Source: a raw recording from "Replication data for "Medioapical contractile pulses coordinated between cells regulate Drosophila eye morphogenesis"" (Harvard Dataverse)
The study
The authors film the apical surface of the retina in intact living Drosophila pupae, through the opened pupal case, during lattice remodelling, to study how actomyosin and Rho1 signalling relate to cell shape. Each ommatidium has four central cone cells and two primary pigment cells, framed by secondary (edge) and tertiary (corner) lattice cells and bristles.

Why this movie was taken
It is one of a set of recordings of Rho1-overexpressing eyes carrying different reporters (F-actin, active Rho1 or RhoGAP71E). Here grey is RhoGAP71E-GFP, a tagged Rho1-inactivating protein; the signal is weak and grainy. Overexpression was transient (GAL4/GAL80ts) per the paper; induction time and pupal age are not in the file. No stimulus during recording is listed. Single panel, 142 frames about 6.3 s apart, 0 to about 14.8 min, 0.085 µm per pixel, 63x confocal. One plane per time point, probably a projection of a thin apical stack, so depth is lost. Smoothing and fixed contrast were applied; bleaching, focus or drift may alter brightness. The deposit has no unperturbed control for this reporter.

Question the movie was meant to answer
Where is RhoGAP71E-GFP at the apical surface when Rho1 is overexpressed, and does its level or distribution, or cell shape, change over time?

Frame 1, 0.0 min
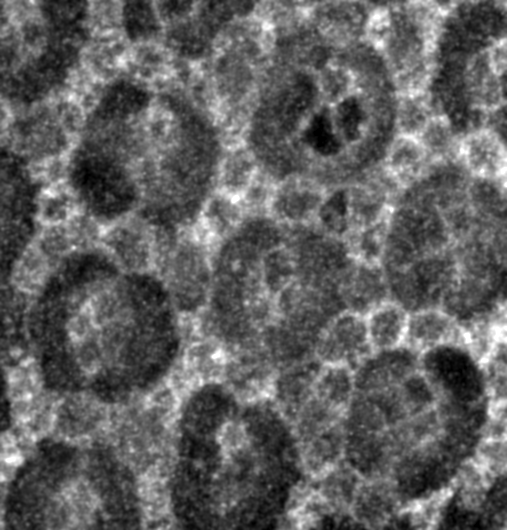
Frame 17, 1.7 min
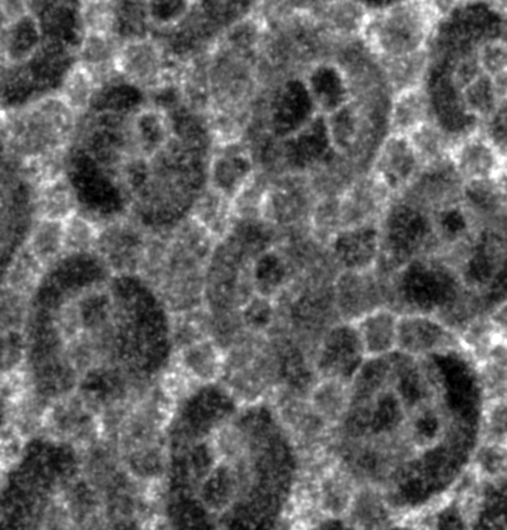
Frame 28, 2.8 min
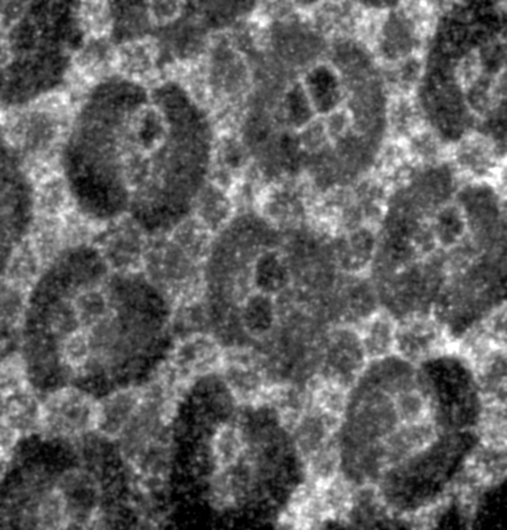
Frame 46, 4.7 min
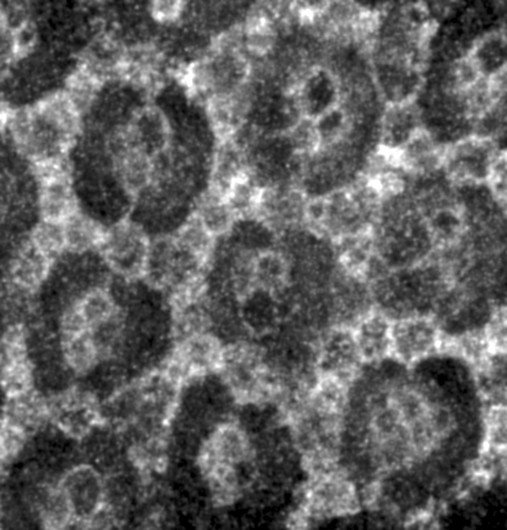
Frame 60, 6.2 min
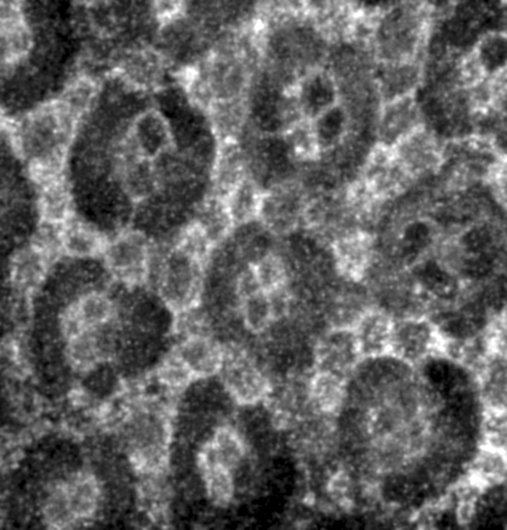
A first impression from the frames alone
Single cone cells repeatedly swing between a wide, RhoGAP71E-empty apex and a small, filled one. Seen: the top ommatidium's lower-right cone cell is wide and empty at 0.0-1.3 min, small and filled at about 2.1-4.2, wide and empty at 5.0-8.0, then small and filled again by 8.7 min. That makes almost two cycles, about 6 min apart. Measured earlier: areas run roughly 10, 3, 8 and 3 µm², medial signal is anticorrelated with area in seven cells, and narrowing often starts with or before filling. The lattice, the expected site of remodelling, shows no such clear size cycle. Established: RhoGAPs can arrive after RhoA activation and end contraction. Inference: the cone cells may act as slow relaxation oscillators with RhoGAP71E as delayed feedback. Domed apices rising and sinking, or passive concentration in a smaller apex, fit as well. With one near-complete repeat, periodicity is not shown.

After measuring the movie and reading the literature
Some fly-eye cone cells widen and narrow individually
In fly eyes making extra Rho1, 6 of 8 traced cone cells slowly switched between a wide outline with little RhoGAP71E and a small, filled one, but one flat image per time point cannot show whether the cells contract, dome through the imaged layer, or follow any rhythm.

What cannot be tested comes first. The movie is one plane per time point, probably a projection, with no membrane, myosin or active-Rho1 marker and no control without Rho1 overexpression. Whether cone cells contract is therefore inferred, and so is any link to Rho1.

What is seen: single cone cells pass between wide, empty profiles and small, filled ones, out of step with their neighbours. The named cell runs 10.0, 3.3, 8.2, 3.2 µm². A second eye without any discontinuity shows it in 2 of 2 traced cells.

Three checks narrow the claim. First, my tracker reads a filled cell as smaller: up to 1.6-fold in synthetic cells of constant size. After a worst-setting correction, 6 of 8 cells keep a 1.35 to 2.60-fold change and the anticorrelation; 2 of 8 lose the anticorrelation. Second, seven lattice cells vary 1.16 to 2.22-fold, the top values partly through contour failures, three others 1.57 to 1.75. The idea that cone cells cycle while the lattice does not is therefore unproven. Third, a jump at frame 19->20, probably refocus or tilt, interrupts the named cell's first narrowing.

No rhythm is shown: 1 of 8 cells has two area peaks. Delayed feedback is neither supported nor excluded. GFP trails narrowing in 7 of 8 contractions, but only 3 of 8 against 1/area, the expectation for a fixed pool being concentrated. With bias correction, and leaving out the contraction across the step, 4 of 7 trail against 1/area, scattered from -62 to +78 s. Whether GFP is recruited or merely concentrated depends on an unknown background.

The projection could have produced much of this. A dome sampled near its top looks small and filled, and deeper it looks wide and empty. At the jump one cell's filling doubled with no area change, and two whole cone groups fade and return. I put real contraction at about 0.45 and doming at about 0.4; both may act together. Frame averaging cannot create minute-long states, which are visible in single frames.

Nearest known work I opened: Myosin-II activity sets cone-cell apical area (PMC5443664), and RhoGAP71E ends Rho pulses in embryos (PMC10659369). What would be new is minute-scale, reversible change of single cone-cell apices. I found no printed account, but the source paper could not be read. Full-depth stacks with a membrane marker, in control and overexpressing eyes, would decide.

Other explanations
1. Individual domes or whole cone groups rising and sinking through a thin imaged slab (about 0.4). For: wide, empty, sharp-rimmed profiles resemble a section below the cap; the step; fading cone groups. Against: no decisive test possible; a full maximum projection containing the cap would disfavour it, but projection details were not available. May coexist with contraction.
2. Delayed RhoGAP71E feedback making a relaxation oscillator (about 0.08, not additive with the others). Tests needed: repeated cycles and a lag beyond geometry. Cycles: 1 of 8 cells has two area peaks. Lag: raw, GFP trails area in 7 of 8 contractions (median 16 s) but only 3 of 8 against 1/area (median -5 s; 5 of 5 expansions positive, median 12 s). After bias correction, 7 contractions outside the step give 6 of 7 positive (median 32 s), 4 of 7 against 1/area (median 15 s, range -62 to +78). Inconclusive, not refuted; 6 s sampling cannot resolve the roughly 4 s GAP delay reported in embryos.
3. Passive concentration against true recruitment: undecided. Raw pool ratios small/large are 0.87-1.11 in 7 of 8 and 1.53 in cenL without background subtraction, but rise with assumed background, and area bias understates small-state pools.
4. Focus drift, bleaching or contour bias alone (about 0.1). It may account for 2 of 8 cells; neighbour asynchrony and the visible outlines argue against it for the rest.

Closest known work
Nearest opened: PMC5443664 (opened, passages): in the pupal eye, loss of Myosin-II enlarges and active Myosin-II shrinks cone-cell apical area. Same: cone-cell area depends on contractility. Differs: steady states, live imaging every 10 min, no pulses in the passages read. Left as new: minute-scale, reversible changes of single cone-cell outlines with RhoGAP71E filling, if they are real area changes.
PMC10659369 (opened, passages): C-GAP/RhoGAP71E terminates RhoA signalling; RhoGEF2 plus C-GAP overexpression gives actomyosin waves, GAP about 4 s after RhoA. Differs: embryo and egg chamber, seconds.
PMC4445457 (opened, passages): unratcheted pulses constrict then relax in ventral furrow cells. Differs: tissue.
PMC3174941 (not opened, abstract): DRhoGEF2 overexpression lengthens amnioserosa contraction. Differs: tissue, reporter.
PMC10737437 (source): could not be opened.

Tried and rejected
Whole-field focus or drift as sole cause: unlikely, because neighbours change out of step. Saturation or overall bleaching: mean stable, under 0.25% saturated.
Withdrawn after checking: that the lattice barely changes (more cells reach 1.57-1.75), and that the GFP lag is fully explained by 1/area (bias correction makes it inconclusive).
Whole-trace lags were scattered, -76 to +38 s. Periodicity: not found. Pool test: inconclusive, because black level and contrast were set before analysis.
Averaging: 3-frame means and 5-frame medians (about 20-30 s) blur lags shorter than that but cannot create minute-scale states, which also show in single frames.

